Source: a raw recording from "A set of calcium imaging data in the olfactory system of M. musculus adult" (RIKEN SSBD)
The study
In vivo two-photon GCaMP imaging of sensory neurons, their terminals in olfactory bulb glomeruli, and mitral/tufted cells, comparing activity during nasal airflow (natural breathing, artificial sniffing or continuous flow) and during odors at several dilutions.

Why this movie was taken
It is one trial of a series pairing benzaldehyde or valeraldehyde with periodic or continuous airflow. Here it is valeraldehyde 1:100 with continuous airflow instead of sniff pulses (inferred from file labels; the odor itself may be pulsed). The tissue is olfactory bulb, mitral/tufted cells, probably dendrites in glomeruli (inferred). GCaMP variant and mouse line are not given. Both panels show the same 509 x 24 µm strip, 0.66 µm per displayed pixel. Top: gray fluorescence, brighter with higher calcium. Bottom: dF/F against the 47-52 s mean; black no change, red +30%, yellow +80%, white +150% or more, blue -25%, cyan -50%. 207 frames, 0.106 s apart, each the mean of 3 scans, cover 47.0-68.8 s of a 76 s recording. Odor onset, about 54 s, is inferred from other trials, not recorded. Blurring, no offset subtraction and no motion or bleaching correction limit interpretation.

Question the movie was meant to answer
Does fluorescence along the strip change around odor delivery under continuous airflow, and if so where, when and in which direction?

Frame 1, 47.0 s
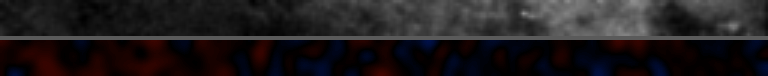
The strip most likely crosses mitral and tufted cells, the output neurons of the olfactory bulb, where their apical dendrites branch into tufts inside glomeruli. Each glomerulus collects axons from sensory neurons expressing one odorant receptor; these axons release glutamate onto the tufts, while periglomerular and other interneurons inhibit them. Depolarization and spikes let calcium into the dendrites, and GCaMP reports it as brighter fluorescence; a fall below baseline would suggest that ongoing firing has been suppressed. Breathing normally delivers odor in pulses, and in other work airflow alone can also drive some sensory neurons through mechanical sensitivity. Continuous flow removes the sniff rhythm, so this trial asks how the output cells respond to valeraldehyde without it.

The cells are now in their pre-odor state, about 7 s before the inferred onset. Resting fluorescence is uneven: one broad, bright region, probably dense neuropil of one or more glomeruli, contains a small brighter spot and borders a dark gap that may be a vessel or sparsely labelled tissue. Changes are weak, patchy and of both signs, with no coordinated response. The slight excess in the dim stretch may be noise, drift or spontaneous activity, since this frame lies within its own baseline window.

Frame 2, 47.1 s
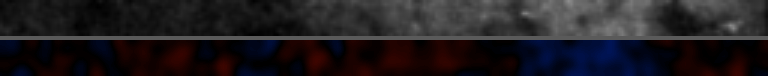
The tufts in the brightest stretch of neuropil now dim together: a domain roughly 80-90 µm long falls about 5% below its baseline mean, up to 8% in places, while the tissue on either side stays near or slightly above its own. Glomeruli of the adult mouse have a median effective diameter of about 78 µm (PMC12686850), so these tufts may belong to one glomerulus. Sister mitral and tufted cells there share sensory input, dendritic coupling and local inhibition, which would let their calcium fluctuate together before any odor. If so, the dip probably reflects a lull in spontaneous or airflow-driven firing.

The drop appears within 0.1 s, fast for GCaMP, whose signal usually decays over one to several hundred milliseconds as calcium is cleared and unbinds. The neighbouring dark gap and its edge stay in place, so a sideways shift of the brain is an unlikely cause, though a small focus change remains possible. A single frame cannot establish inhibition; recurrence in the same domain would favour a glomerular unit.

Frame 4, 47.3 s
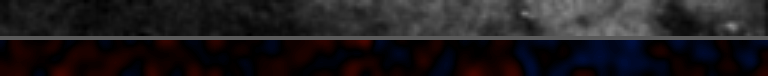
The tufts in the brightest neuropil are drifting back toward baseline, with no sign of a coordinated response before odor. Their deficit, clearest at 47.1 s, shrinks within about 0.1 s and by 47.3 s has broken into shallow patches, though most of the domain still sits slightly below its mean. A shared lull in firing could end this way, as renewed spikes or synaptic input let calcium back into the dendrites.

Three successive low frames make single-frame noise less likely, but they don't establish a glomerular unit: a small focus shift, or a baseline mean raised by later activity, would also leave this whole stretch low. Bright neuropil also yields more photons, so small shared offsets show there more clearly than in dim tissue.

Elsewhere the sign flips from frame to frame, including beyond the dark gap, where a slight excess has become a mixed, partly negative patch. That looks like noise rather than activity spreading between glomeruli.

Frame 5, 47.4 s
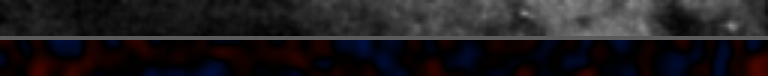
The tufts in the brightest neuropil are back at their resting calcium level, still well before odor. The shared deficit of the last three frames has given way to small patches of both signs around the baseline mean, like those in the rest of the strip. The return counts against a baseline inflated by later activity as the main cause, since that would have kept the whole domain low.

The dip therefore lasted about 0.3 s. That would suit a brief lull in firing, with calcium refilling the dendrites as spikes or synaptic input resumed. It would also suit a small movement of tissue through the focal plane: the animal's breathing can shift the brain even when nasal airflow is steady. Repetition at a regular breathing-like interval, especially with the edge of the dark gap shifting too, would favour movement. So far the output cells show no sustained activation or suppression, only a faint fluctuation that sets a rough floor for judging later responses.

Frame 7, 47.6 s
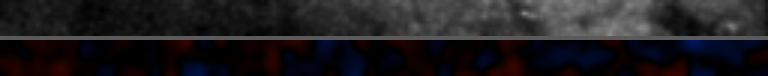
The tufts in the brightest neuropil slip slightly below baseline again, with no sustained response before odor. They fall about 3% at 47.5 s, roughly 0.4 s after the first dip was clearest, and by 47.6 s the deficit has thinned to shallow patches there while a faint low signal appears beyond the dark gap. The two ends of the domain dip together, which photon noise alone would rarely do. Patches of the adjoining dimmer neuropil are low as well, which weakens the idea of one glomerulus fluctuating as a unit.

A repeat after 0.4 s would fit breathing at 2-3 Hz, through brain motion or residual respiratory input, but two dips don't make a rhythm, and the gap's edge shows no matching shift. Renewed lulls in firing remain possible, though the change barely exceeds the flicker elsewhere.

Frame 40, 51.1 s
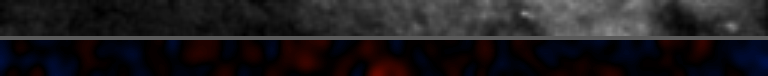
The output cells remain in their resting state about 3 s before the inferred odor onset; 3.5 s of continuous airflow have brought no lasting activation or suppression. The brightest neuropil, the small bright spots and the dark gap keep their places, so the tissue has not drifted appreciably.

The brightest tufts keep wavering as a group: they rise about 5-7% above baseline from 48.6 to 49.0 s, fall back by 49.1 s, and lie within about 3% of it around 51 s. Both ends of this domain, roughly 85 µm long, move together, while its neighbours vary less and independently. Shared spontaneous or airflow-driven activity in one glomerulus is therefore likelier than noise or sideways movement, though a focus wobble isn't excluded. In other work, resting activity differs between glomeruli and depends partly on nasal airflow (PMC13116878). There is no steady breathing-like beat.

The dimmer neuropil shows a weak excess across several hundred micrometres at 51.0 s that has mostly gone 0.1 s later, leaving one small patch; that suits noise or slight movement. A convincing odor response should be larger, persist across frames and stay in place.

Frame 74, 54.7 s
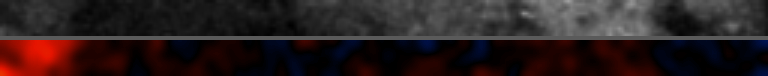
The output cells at the dim end of the strip, far from the brightest neuropil, now switch on abruptly, most likely the first odor response. Calcium there jumps about 20% above baseline, 30% in places, between 54.6 and 54.7 s, with no build-up beforehand, and raw fluorescence rises too. The active domain spans at least 50 µm and is cut off by the field edge, so it is plausibly part of one glomerulus. Sensory axons there probably carry a valeraldehyde-sensitive receptor. Their glutamate would depolarize the sister tufts together, and spikes and NMDA receptors would admit calcium.

The rise comes about 0.7 s after the inferred onset, a delay that may include odor delivery. Structures elsewhere hold their places, arguing against movement, though persistence is still untested. The nearby dim tissue barely changes, suggesting selective input rather than general arousal.

The brightest tufts have stayed about 3-5% high since 54.2 s. They rose briefly by about 10% at 52.8 s and fell back, so this is within their own pre-odor fluctuation, though weak activation or drift is possible.

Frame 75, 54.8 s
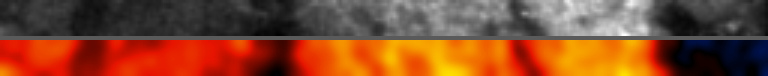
Most output cells along the strip now respond almost at once: in about 0.1 s, calcium climbs to roughly 30-35% above baseline in the dim tissue and 55-60% in the middle and brightest neuropil. Strong valeraldehyde probably activates several receptor types, so sensory axons in neighbouring glomeruli excite many mitral and tufted cells together. Coupling and excitation among tufts may sharpen the onset.

Narrow, weakly responding bands divide the active tissue into stretches about 50-150 µm long, possibly separate glomeruli, though vessels could also make such gaps. Tissue beyond the dark gap stays near or slightly below baseline, which argues against a global brightness change; its cells may lack suitable input or be inhibited. Major landmarks hold their places, so movement is an unlikely main cause.

The far end led by about one frame and is still rising, from about 20% to 35%, so its earlier isolation was mostly a head start. Unsubtracted offset may understate responses in dim tissue.

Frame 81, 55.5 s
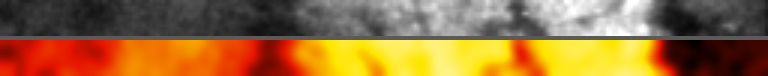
The output cells' response peaks near 55.0 s, ebbs, then surges again in only part of the strip. Calcium reaches about 140% above baseline in the middle neuropil, clipping the scale in places, about 120% in the brightest tufts and about 80% in the neighbouring dim tissue. The brightest tufts fall to roughly 40% by 55.4 s, then jump to about 90% within 0.1 s, together with the middle neuropil. The dim tissue merely declines, so a global brightness change is unlikely; landmarks also hold their places.

A shared second burst of firing is the simplest reading. Pulsed odor, residual breathing, or tufted-cell bursting shaped by periglomerular inhibition could pace it, but two surges don't establish a rhythm.

Tissue beyond the gap rises in step, by about 10-20% at the first peak. The gap between them brightens less than this tissue does, so weak local excitation is likelier than stray light from the bright neighbour, weakening my suggestion of inhibition. The weak band near the far end fills in by 55.0 s, so it was a late responder rather than a fixed border.

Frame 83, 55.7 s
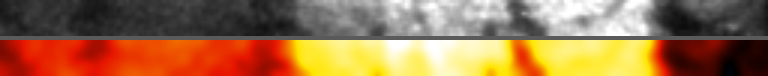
The second surge of output-cell activity crests and starts to level off, while the dim neuropil continues to decline. Between 55.5 and 55.6 s, calcium in the middle neuropil climbs from roughly 90% to 130% above baseline on average, and beyond 150% in places, where the scale clips. The brightest tufts rise from about 90% to 115%. At 55.7 s both ease only slightly, so firing is probably no longer accelerating and calcium entry roughly balances clearance.

The dim tissue eases from about 50% to 40%. Its cells may be receiving weaker, adapting sensory input or stronger inhibition, while sister cells in the active domains are re-excited together; neither cause is visible here. The two crests lie about 0.6 s apart, so if the surges repeat, the rate would be near 1.7 Hz.

Beyond the dark gap, a patch rises faintly with this surge too, by about 10-15%, less than at the first peak. Its cells therefore seem to receive weak input with the same timing.

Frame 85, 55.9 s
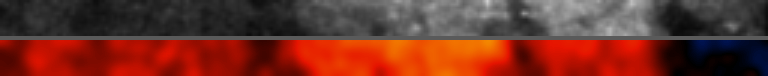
The output cells' second burst ends abruptly, and their dendrites shed calcium within about 0.2 s. The brightest tufts drop from roughly 100% above baseline to 60% and then 30%, and the middle neuropil from about 125% to 80% and then 45%. Losing nearly half the excess per frame is about as fast as a fast GCaMP variant usually decays, so firing probably stopped in both domains almost together, leaving pumps and buffers to clear the calcium. A pause in sensory input or feedback inhibition from periglomerular and granule cells could cause that; the frames cannot separate them. The balance of entry and clearance I inferred at 55.7 s was only a brief crest.

The dim tissue falls proportionally less, from about 40% to 20%, suggesting weaker, less synchronized firing. Landmarks stay put, making movement an unlikely main cause. Beyond the dark gap, a patch that rose with the burst falls back to about 5% below baseline; in one frame, so small a dip could be suppression or noise.

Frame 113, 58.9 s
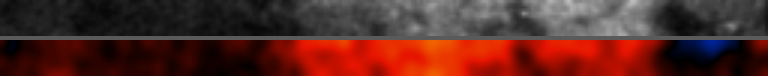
The two strongly driven domains now fire in repeated bursts that the dim neuropil follows only weakly. Crests have come every 0.60 s since 55.0 s, about 1.67 Hz. Within this cycle, calcium in the middle neuropil and brightest tufts drops to about 10-25% above baseline at 58.3 s, reaches roughly 90-95% by 58.7 s, then falls to 25-35% by 58.9 s. Odor pulses probably pace the bursts. The interval hardly varies and equals the artificial-sniff period of the companion periodic-airflow trials. There the brightest tufts follow each clean-air sniff, yet here they showed no such beat before odor, so rhythmic airflow was probably absent until then. Breathing or a network oscillation is less likely.

The middle neuropil's crests have sunk from about 140% to 90-95%, and the dim tissue now swings only between about 5% and 18%. Receptor adaptation, weaker transmitter release or stronger inhibition could explain this uneven decline; bleaching alone could not.

Beyond the dark gap, a patch dips about 10% below baseline, 15% in places, in each trough and returns to it or slightly above at each crest. Weak excitation therefore seems to alternate with suppression, perhaps lateral or local inhibition; the return to baseline argues against a lasting focus shift.

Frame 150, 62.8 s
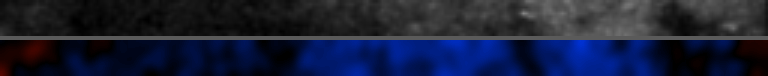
The output cells have stopped bursting and settled below their pre-odor calcium level. The last crest comes at 60.4 s; calcium in the driven domains then falls through baseline at about 60.8-60.9 s with no further burst. The brightest tufts reach about 23% below baseline by 61.2 s, stay near 20% below until about 62.4 s and ease to 12% below by 62.8 s, while the middle neuropil sits about 12-15% low throughout. The odor has probably gone, though its end is not recorded. The rhythm's absence here suggests the bursts depended on odor drive rather than on steady brain motion.

The deficit is larger in the two domains that fired hardest, which suggests an after-effect of activity, but the brightest tufts sink deepest although the middle neuropil had the higher crests. Their resting activity may simply have been greater, leaving more to lose. Calcium-activated potassium currents, lingering periglomerular or granule-cell inhibition, or adapted sensory axons releasing less transmitter could each lower resting firing. The dim tissue sits only about 5% low and the far end is back at baseline, though unsubtracted offset may hide part of any drop.

The patch beyond the gap stays about 10% low for roughly a second after the last burst and is near baseline by 62.8 s. That recovery and the steady landmarks argue against uniform bleaching or movement as the main cause, although bleaching may contribute.

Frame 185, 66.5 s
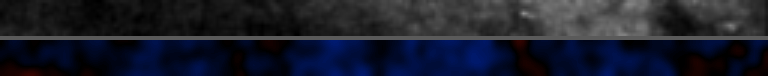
The output cells are recovering from their post-odor low, but unevenly. The brightest tufts, 12% under their pre-odor level at 62.8 s, are now within about 5% of it, while the middle neuropil has climbed only from about 12% to 7% low and the dim tissue remains about 3-4% low. Tissue beyond the gap stays near baseline. No odor-like burst appears; the brightest tufts alone waver, between about 1% and 13% below baseline over the last two seconds, without a regular beat, so the rhythm remains absent under continuous airflow.

Recovery over several seconds is far slower than GCaMP decay, so it probably tracks returning resting activity as potassium currents wane, inhibition fades or sensory axons recover from adaptation. The wavering resembles this domain's own pre-odor fluctuation, which suggests its spontaneous or airflow-driven activity is coming back. Bleaching alone would not lift the brightest tufts selectively, though it may contribute to the remaining deficits.

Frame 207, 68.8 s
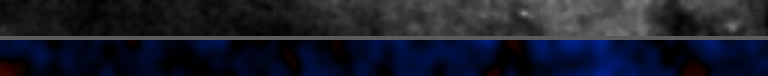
The output cells end the movie without a new odor-like burst, within a few percent of their pre-odor calcium level. The brightest tufts alone waver: they reach about 4% above baseline at 67.6 s, dip to 8% below by 67.9 s, return to baseline near 68.3 s, then sink to 7-9% below from 68.6 s to the end. The middle and dim neuropil do not follow, ending about 2-4% low. These swings match the same domain's pre-odor fluctuations in size, so its resting activity has probably resumed, through spontaneous firing or steady airflow drive to one glomerulus; slight focal motion is possible, though the landmarks hold. They do not show that the rhythm has returned.

The middle neuropil has now caught up, so the driven domains both recovered within about 7 s of the last burst.

Overall, continuous airflow did not prevent a strong response near the inferred odor onset: repeated excitation in two domains, an early response in dim tissue that fell to a weak one, and a weak rise and fall beyond the gap. A reversible after-effect is plausible, while the small deficit left almost everywhere could be bleaching.

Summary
Mitral and tufted cells, probably seen here as dendritic tufts in glomeruli, receive glutamate from odor-sensing axons and inhibition from local interneurons; GCaMP reports the resulting calcium. From 47.0 to about 54.6 s, their calcium showed only weak fluctuations, largest in the brightest tufts, where a domain about 85 µm long wavered as a unit by a few percent, up to 11%. At 54.7 s, cells at the dim far end rose first, and by 54.8 s most of the strip had followed; tissue beyond the dark gap rose weakly from 55.0 s. The middle neuropil and brightest tufts then fired in repeated bursts. In the brightest tufts there are ten crests, 0.60 s apart, from 55.0 to 60.4 s; the crests weaken from about 120% to 85% above baseline while the troughs deepen from about 40% to 10%. The dim tissue fell within about 1.5 s from nearly 80% to a weak, still rhythmic response of 5-25%. A patch beyond the gap rose with each early burst and later dipped about 10% below baseline between bursts. By about 60.9 s the brightest tufts had dropped below baseline, staying near 20% low until about 62.4 s. They recovered over several seconds and ended a few percent low, like most of the strip.

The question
Yes: fluorescence changes strongly near the inferred odor onset, but the movie answers the question only partly. The 47.0 and 47.6 s frames show the quiet baseline. The 54.8 s frame shows a broad increase, about 30-35% in dim tissue and 55-60% in the middle and brightest domains. The 58.9 s frame shows excitation persisting in those two domains while a patch beyond the gap dips. The kymograph dates bursting in the brightest tufts to about 54.8-60.7 s and the later decrease to 60.9 s onward. Where, when and in which direction are clear; cause is not, because odor timing and breathing were unrecorded. The replicate trial shows the same sequence in the same places, about 0.2 s later.

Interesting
1. The brightest tufts burst at 1.67 Hz during the response, with no comparable rhythm before or after. Odor pulses are the likeliest pacemaker: the interval varies by only about 10 ms, is the same in the replicate, and equals the artificial-sniff period of the companion periodic-airflow trials. There this same domain follows each clean-air sniff, so its lack of a beat before odor here argues against rhythmic breathing airflow or a mislabelled sniff trial. The rhythm is near certain, its source probable. Record respiration, flow and nasal odor concentration, then vary the pulse rate.

2. The dim far end led by about one frame, here and in the replicate, and the dim tissue beside it peaked with the bright domains, yet both soon sank to a weak response while the bright domains kept bursting. Their sensory axons may adapt faster, or their cells may receive stronger inhibition. The divergence is clear, the cause speculative. Image axons and tufts together, with and without GABA blockers.

3. After bursting, calcium fell below baseline most in the brightest tufts, then recovered within about 7 s. In the companion periodic-airflow valeraldehyde trial, this domain's sniff-locked signal shrank from about 39% to 10% just after odor and regrew to 35%, which suggests a temporary loss of airflow-driven input or excitability. The patch beyond the gap was low between late bursts and for roughly another second after them, so lateral inhibition and a local after-effect both remain possible. Confidence is moderate; bleaching could explain the last few percent, and focal shifts may contribute. Use blank trials, a calcium-insensitive reference dye and electrical recordings.

